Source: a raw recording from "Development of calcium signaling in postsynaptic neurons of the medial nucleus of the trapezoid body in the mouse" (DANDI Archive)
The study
The authors image calcium in neurons of the medial nucleus of the trapezoid body (MNTB), an auditory brainstem relay driven by the calyx of Held, in slices from mice aged one day to three weeks (hearing onset is at about day 12). Transmitter receptor agonists or trains of electrical stimuli are given, to ask how calcium signalling through these receptors changes with age.

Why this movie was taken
It is one of many recordings in that age series, here a postnatal day 3 mouse (sex not recorded) with GABA and glycine applied; the session label names only GABA. Times and doses of application are not stored. Widefield fluorescence of GCaMP, brighter when calcium rises. Left: fluorescence, fixed contrast, not bleach-corrected. Right: change from each pixel's level in the first 40 s, roughly bleach-corrected, smoothed, background not subtracted; black -10.2%, dark grey no change, white +30.5%. Motion is not corrected: paired light and dark edges suggest tissue movement, slowly darkening cells may be bleaching, and bands or uniform shifts may be optical. 199 frames over 595 s, about 3 s apart; pixels binned 2x2; scale not recorded; view may be rotated or mirrored. Not chosen for content; it may be uneventful.

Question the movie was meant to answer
Does calcium in MNTB cells at this age change when GABA and glycine are applied, and if so in which cells, when and for how long?

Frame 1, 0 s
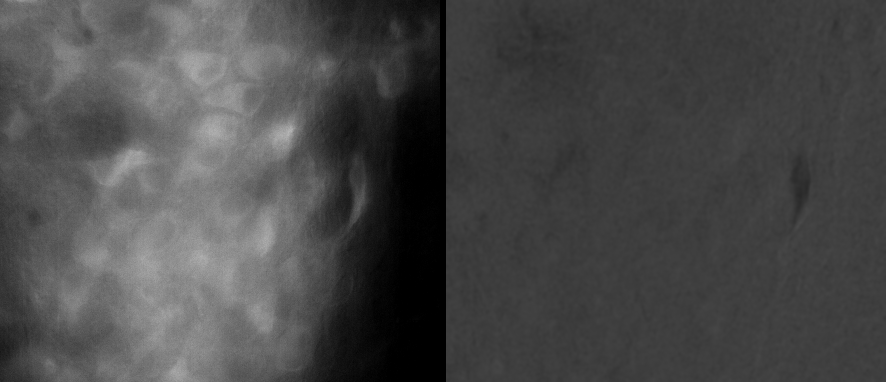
The MNTB principal neurons, the relay cells of this auditory nucleus, lie packed together here as rounded or polygonal GCaMP-labelled somata. Several have a paler rim around a darker centre, probably a nucleus that excludes the sensor, while out-of-focus cells add a haze. Labelling fades out toward one side, perhaps the border of the nucleus or of the labelled tissue.

In mature animals each neuron is driven by one giant glutamatergic calyx of Held, and GABA and glycine inhibit it. At postnatal day 3, from other work, the first larger terminals are only just forming on MNTB somata (PMC5395213) and hearing is more than a week away. Young neurons commonly hold high chloride, because NKCC1 import outweighs KCC2 export, so opening GABA-A or glycine receptors can let chloride out and depolarize the cell (PMC4585146). If that opens voltage-gated calcium channels, GCaMP should brighten; if the receptors merely shunt or hyperpolarize, it should not. The experiment tests which occurs.

For now most cells sit at resting calcium, the change map being almost uniform. Cell brightness at rest reflects sensor expression and focus as well as calcium. One slender, crescent-shaped cell at the labelled margin is locally below its own 40 s average. The tissue there already shifts during the baseline, and the light from the cell and its surroundings together gains no more than other tissue, so movement is likelier than a calcium rise.

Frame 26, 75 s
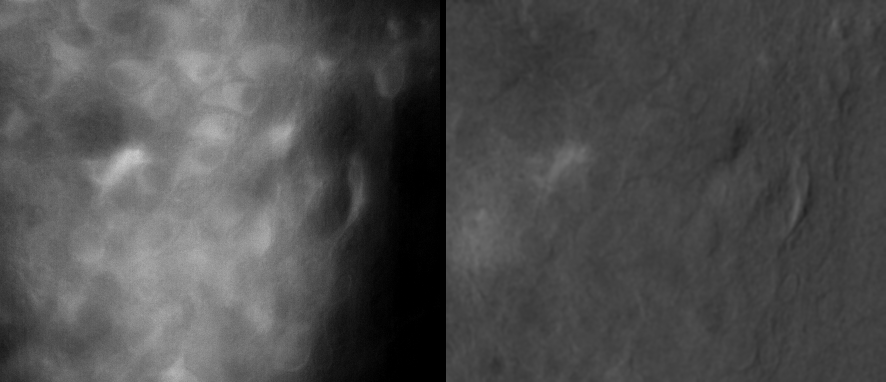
Calcium is probably climbing slowly in one irregular, already bright cell with short processes, while most MNTB principal neurons stay near rest. This cell brightens mainly from about 36 s and is still rising at 75 s, when its brightest part is about 5-6% above baseline. That gain remains when the cell is followed as it shifts, so sideways movement does not explain it. Its signal extends into fine processes, so the whole cell seems involved. A diffuse patch nearby brightens from about the same time but levels off by about 70 s, perhaps an out-of-focus cell or cells.

A ramp of tens of seconds in a single cell is unlike the abrupt, shared rise expected if GABA or glycine depolarized many neurons at once. Slow spontaneous signalling, glial calcium, gradual loss of calcium control or the cell coming into focus could all explain it; without application times, a drug effect cannot be excluded.

One bright cell near the labelled margin dims by about 1%. The tissue as a whole is not fading, so a focus shift explains this better than bleaching. The crescent-shaped cell now has paired light and dark edges, which report tissue movement rather than calcium.

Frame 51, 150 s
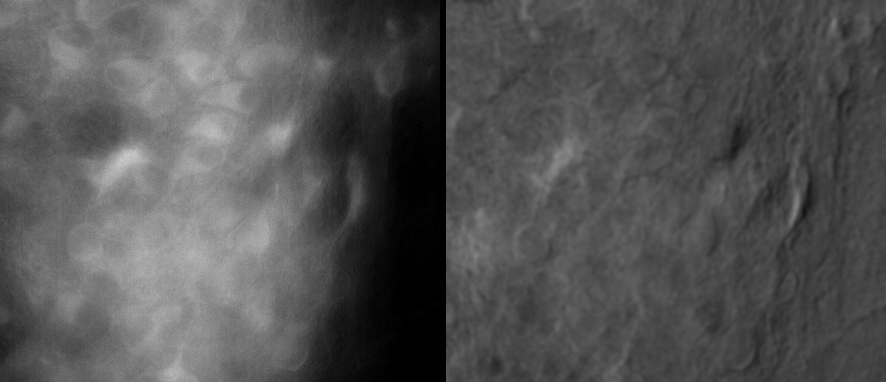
The irregular cell with short processes has stopped climbing and holds a plateau: its signal changes little from about 87 s to 150 s, in both soma and processes. If this is calcium, entry or release is now roughly balanced by pumping, at a level about 6% brighter than at the start. A plateau lasting over a minute does not resemble spike-driven transients, which would be expected to decay within seconds. The cell could be a glial cell or a neuron slowly losing calcium control, but its identity is unknown. The diffuse patch nearby also persists with little further growth.

The other MNTB cells show only a slow shared creep, about 1.5-2% above baseline by 147 s, and no distinct cellular rise. Between 147 and 150 s the labelled tissue begins to brighten everywhere at once, too recently to interpret as a response to GABA or glycine. Thin rims sharpen gradually around several somata, and paired edges strengthen near the labelled margin, which points to slow tissue or focus drift. A focus change could still contribute to the irregular cell's gain.

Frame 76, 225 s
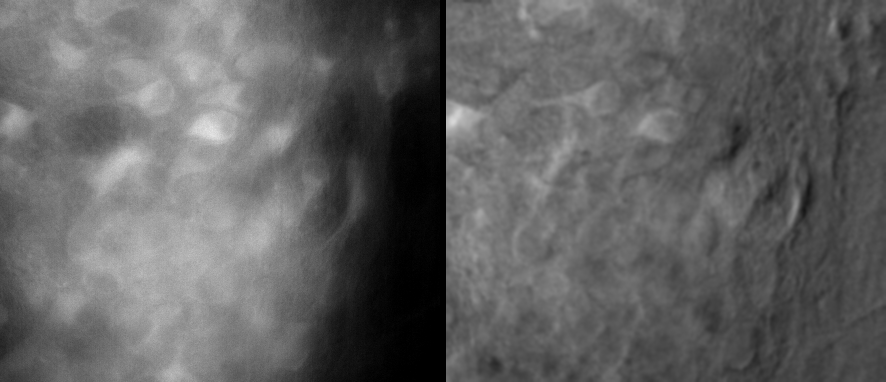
The labelled tissue brightens together, and distinct calcium rises then appear in individual MNTB cells. Between about 147 and 165 s fluorescence steps up by roughly 2%, reaching half its rise within a few seconds across the labelled nucleus; it then climbs more slowly to about 6% by 225 s. The step is strongest away from the labelled margin and is not proportional to resting brightness, unlike lamp flicker. It could be calcium in many blurred cells and neurites as GABA and glycine arrive, but it has little cell outline, so an optical change at solution exchange may contribute.

A cell cut off by the field edge leads. It starts upward with this step, climbs steeply between 186 and 201 s and peaks by about 210 s. A soma with a long tapering process brightens gradually from about 174 s, process included. A third, rounded neuron rises mainly after 201 s, strongest beside its paler nucleus. A small angular cell deeper in the nucleus flares only from about 171 to 195 s.

Onsets soon after a shared change fit chloride-loaded neurons depolarized to different degrees. Spontaneous activity remains possible, although prehearing bursts in vivo depend on the cochlea (PMC8871368), which a slice lacks. The irregular cell keeps its own brightness but stands out less as the tissue brightens.

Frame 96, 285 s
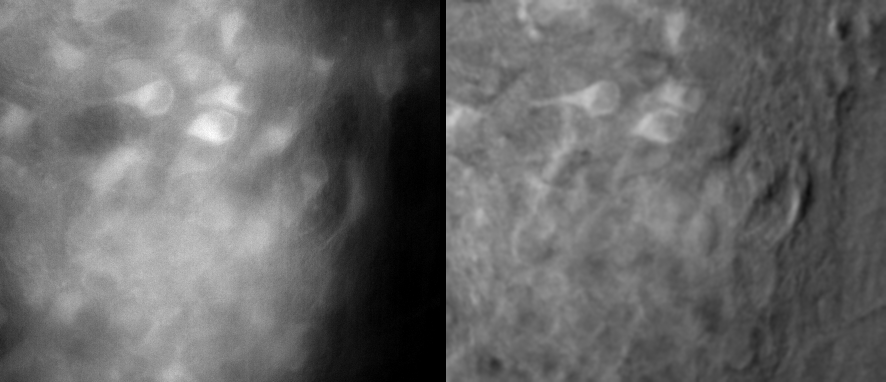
Calcium elevation is spreading to a few more MNTB cells while the first responder recovers, so each cell follows its own time course. The cell at the field edge falls gradually from its peak but stays above baseline, which suggests that clearance now outpaces entry or release. The soma with the tapering process keeps rising until about 264 s, then holds, its process still raised. The rounded neuron reaches a plateau by about 250 s. Its immediate neighbour climbs from roughly 225 s, fastest near 246 s, about half a minute behind it. An elongated cell near the upper margin brightens from about 240 s and is still climbing at 285 s.

Plateaus this long suggest sustained entry or slowed extrusion rather than single spikes. Lingering GABA and glycine could keep chloride-loaded cells depolarized, but staggered spontaneous activity or declining slice health remains possible.

Most neurons show no distinct rise of their own, yet the labelled tissue keeps brightening together until about 260 s and then levels off near 8% above baseline. This blurred component could be modest calcium elevation in many deep cells and neurites. The irregular cell's signal persists beside a dark edge, because the cell has shifted.

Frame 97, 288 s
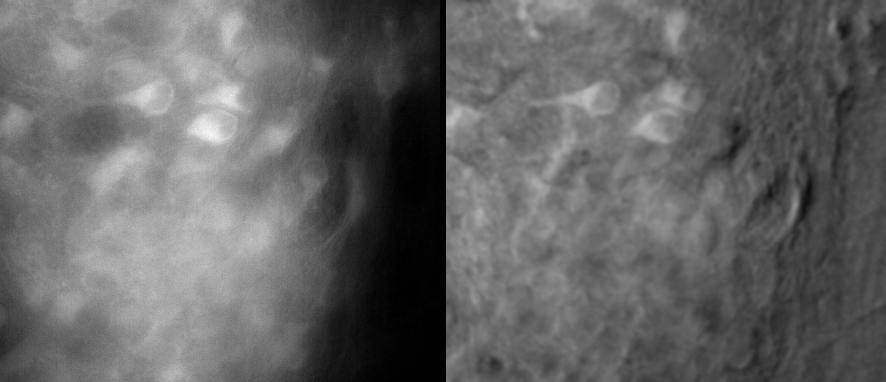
The MNTB cells do not visibly change over these 3 s. The soma with the tapering process, the rounded neuron, its neighbour and the elongated cell near the upper margin all stay raised, and no further cell joins them. The small differences elsewhere are no larger than the usual flicker between frames.

One interval this short cannot separate a true plateau from a slow drift. It does show that no fast, shared calcium transient began or ended here, in keeping with the gradual, cell-by-cell time courses so far. In the raised cells, calcium entry or release is probably still close to balanced by extrusion. Prolonged depolarization by GABA and glycine could sustain that, but so could repeated firing blurred together by the sensor's slow decay, or weakened calcium clearance. The paired edges at the labelled margin persist unchanged, so they still report tissue displacement rather than cell signalling.

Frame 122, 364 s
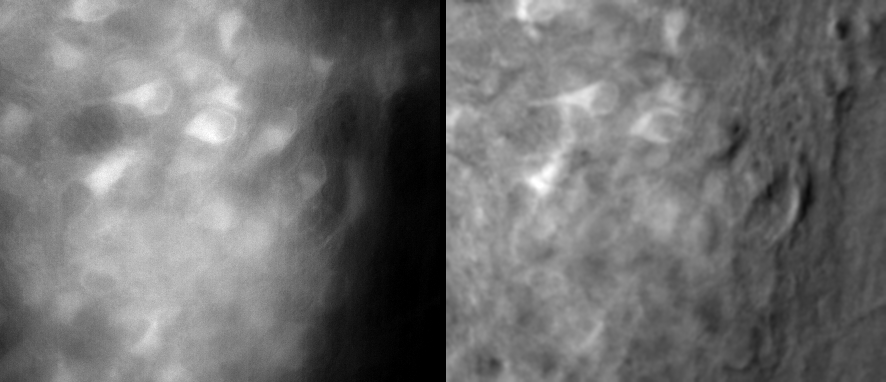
Calcium has just jumped in the irregular cell that ramped slowly before 90 s, now seen as an elongated soma below the tapering cell. Having drifted, it showed only a pale strip beside a dark edge. Between about 357 and 363 s its own brightness rises by about 7% of baseline along its body, far faster than its first ramp or the other climbers. One cell can therefore produce both a slow ramp and a fast transient.

Two cells began earlier. A small angular cell deeper in the nucleus rises from about 325 s and levels off by 350 s, and a cell cut off at the upper field edge climbs from about 336 s to 364 s. Depolarization by GABA and glycine could drive these rises, but spontaneous firing in a few cells would look similar.

A blurred, probably deeper cell peaks near 304 s, loses most of its rise by 330 s and begins rising again from about 345 s, so clearance works there. The upper-margin cell peaks at about 306 s. The rounded neuron and its neighbour hold their brightness, but their excess over the surrounding tissue shrinks, as does the first responder's, because the tissue resumes brightening after about 300 s. They are probably recovering slowly beneath that haze.

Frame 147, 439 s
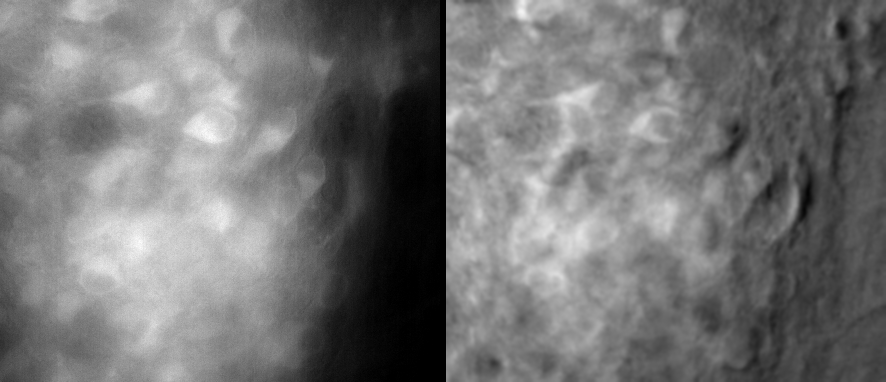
Calcium activity is shifting deeper into the nucleus as the elongated cell recovers. Its transient falls steeply from about 370 to 380 s and is largely gone by 388 s, uncovering the same pale strip and dark edge as before. That supports a brief calcium rise on top of tissue drift, and shows this cell can still clear calcium within tens of seconds.

Meanwhile the blurred, probably deeper cell that peaked near 304 s completes a second, slower rise, reaching a plateau by about 415 s. A neighbouring cluster then brightens gradually from about 403 s and more strongly by 439 s, when a rounded soma also shows raised cytoplasm around a darker nucleus. Scattered light from deep cells probably enlarges this patch, so I cannot count the responders.

The cluster could be chloride-loaded neurons depolarized as GABA and glycine penetrate the slice, but local spontaneous or glial activity fits too. The upper-edge cell passes its peak near 370-385 s, the small angular cell fades slightly, and the tapering cell declines slowly. These distinct rises remain unsynchronized, riding on a tissue-wide brightness that is still creeping upward.

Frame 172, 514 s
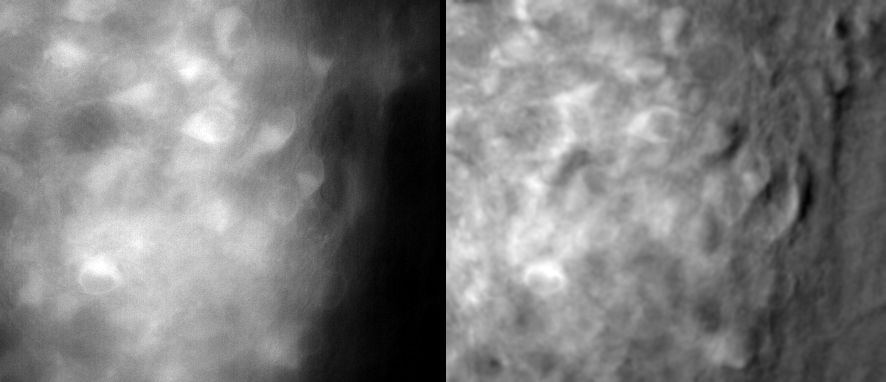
Calcium is now building strongly in single MNTB cells within the deeper cluster and elsewhere. The rounded soma identified at 439 s climbs fastest until about 457 s, together with the surrounding glow, then more slowly to about 504 s while the glow levels off. Its cytoplasm forms a bright cap around a darker centre, probably the nucleus, so the signal comes from a resolvable cell and not only scattered light. Over the same early period a cell toward the upper margin, on the side away from the labelled margin, brightens from about 438 to 460 s and then holds. A compact cell above the first rounded neuron rises from about 465 s, fastest between 483 and 500 s. A blurred cell at the lower labelled margin climbs gradually throughout.

These slow, sustained rises suggest continuing calcium entry or weakened clearance. Lingering GABA and glycine could depolarize chloride-loaded neurons, but spontaneous activity or declining slice health fits as well. The tapering cell stays elevated, though it stands out less from its surroundings.

Tissue on the side away from the labelled margin keeps brightening broadly. Its uncorrected fluorescence rises too, so bleach correction does not create this; blurred calcium signals from deep cells probably contribute, although an optical change is not excluded.

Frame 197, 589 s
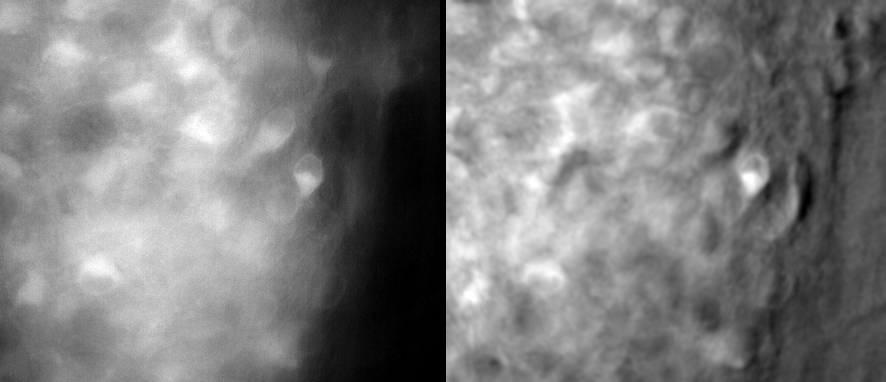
A fresh calcium rise takes hold in a single MNTB cell beside the labelled margin while the deeper cluster begins to recover. This teardrop-shaped soma turns upward at about 510-520 s, climbs fastest between roughly 535 and 560 s, then stays high from about 570 s, roughly 24% above baseline. The gain fills its cytoplasm at one pole and the thin rim around a darker centre, probably the nucleus, so calcium explains it better than the drift seen nearby.

The rounded soma in the cluster declines slowly and the surrounding glow fades slightly, suggesting that clearance is regaining ground. A cell near the field edge beside this cluster brightens gradually until about 560 s, and another toward the upper margin starts climbing at about 577 s, too late to follow its recovery.

Such late, scattered onsets fit ongoing spontaneous activity or uneven depolarization by lingering GABA and glycine. The broad tissue signal stops growing after about 545 s, near 14% above baseline, while single cells still respond, so the two components are at least partly independent. Without application times, the individual rises cannot be assigned to the drugs.

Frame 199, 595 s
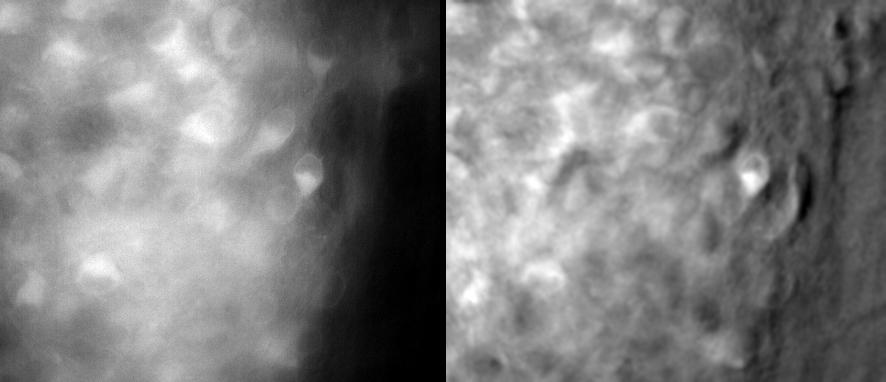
The MNTB cells mostly hold their calcium levels over these last 6 s. The teardrop-shaped cell beside the labelled margin stays high in its cytoplasmic pole and rim, and the rounded soma of the deeper cluster remains raised. Only the late cell toward the upper margin is still climbing. The interval is too short to show whether the latest rises would recover.

Across the whole recording, about sixteen cells showed distinct rises, one or a few at a time, and nearly all began during or after the tissue-wide step at 147-165 s. That step grew into a broad elevation that never returned to baseline. Some cells recovered within tens of seconds, while others stayed raised for minutes. If GABA and glycine caused this, they probably depolarized many neurons slightly and some enough to admit much more calcium, with differences in chloride, receptors or drug access setting the timing. An optical change, spontaneous activity or failing calcium control could each explain part of it.

Neurons without a distinct rise cannot be called inhibited, since shunting, weak drug delivery or blur could hide them. The irregular cell's early ramp remains the main exception before the step; its fast transient near 360 s was clearly calcium.

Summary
Immature MNTB neurons can admit calcium through voltage-gated channels when depolarized, then pump it out or store it. If chloride is high, as is known in many young neurons (PMC4585146), GABA and glycine could provide that depolarization. GCaMP reports the balance between calcium supply and clearance.

Until about 147 s most cells stayed near rest; one irregular cell ramped up by 5-6% from 36 s and a diffuse patch rose beside it. Between 147 and 165 s labelled tissue brightened everywhere together by about 2%, then climbed to about 14% by 545 s. Distinct cellular rises followed. A cell at the field edge, a soma with a tapering process and a rounded neuron rose by 225 s, then a neighbour and an elongated upper-margin cell by 300 s. The irregular cell gave a fast transient from about 357 s, largely gone by 388 s. A deeper cluster rose from about 403 s, its rounded soma peaking near 510 s. A teardrop-shaped cell rose from about 515 s and stayed high to the end.

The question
The movie answers this partly. Calcium probably changed in two ways: a broad, synchronous brightening from 147 s, and stronger, staggered rises in about sixteen cells. Nearly all distinct rises came during or after the broad step (225 s, 288 s, 364 s, 439 s, 514 s, 595 s), and lasted from about 25 s to several minutes. Another recording of the series, from a day 2 mouse, also changes abruptly at about 140-155 s, with some cells brightening, so drug may have arrived near that time; this is an inference. The broad rise is not a product of bleach correction, since uncorrected fluorescence rises, and the unlabelled border gains little. It has little cell outline, however, so an optical change could contribute. Without application times or a drug-free control, spontaneous activity and declining slice health remain possible, and quiet cells cannot be called inhibited.

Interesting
1. Calcium handling differs between cells and within one cell: the irregular cell first ramped over nearly a minute, then later lost most of a fast transient within about 25 s, while the tapering cell stayed high for minutes. This could reflect different firing, buffering or extrusion. I am fairly sure of the time courses, not the cause. Paired electrical recording and imaging, then blocking extrusion or calcium channels, would test it.

2. A shared step precedes scattered cellular rises. Many neurons may be depolarized together while only some, later, cross the threshold for large calcium entry. Confidence is moderate for the order, low for the cause. Repeating it with vehicle, then with GABA-A and glycine receptor blockers, NKCC1 block or calcium-channel block, would separate drug from optical change.

3. The tapering cell's process brightens along with its soma (225 s, 288 s), suggesting calcium entry in the neurite too. I am moderately confident, since soma fluorescence, drift or diffusing sensor could contribute. Faster two-photon line scans, with dye filling to identify axon or dendrite, would show where entry starts.

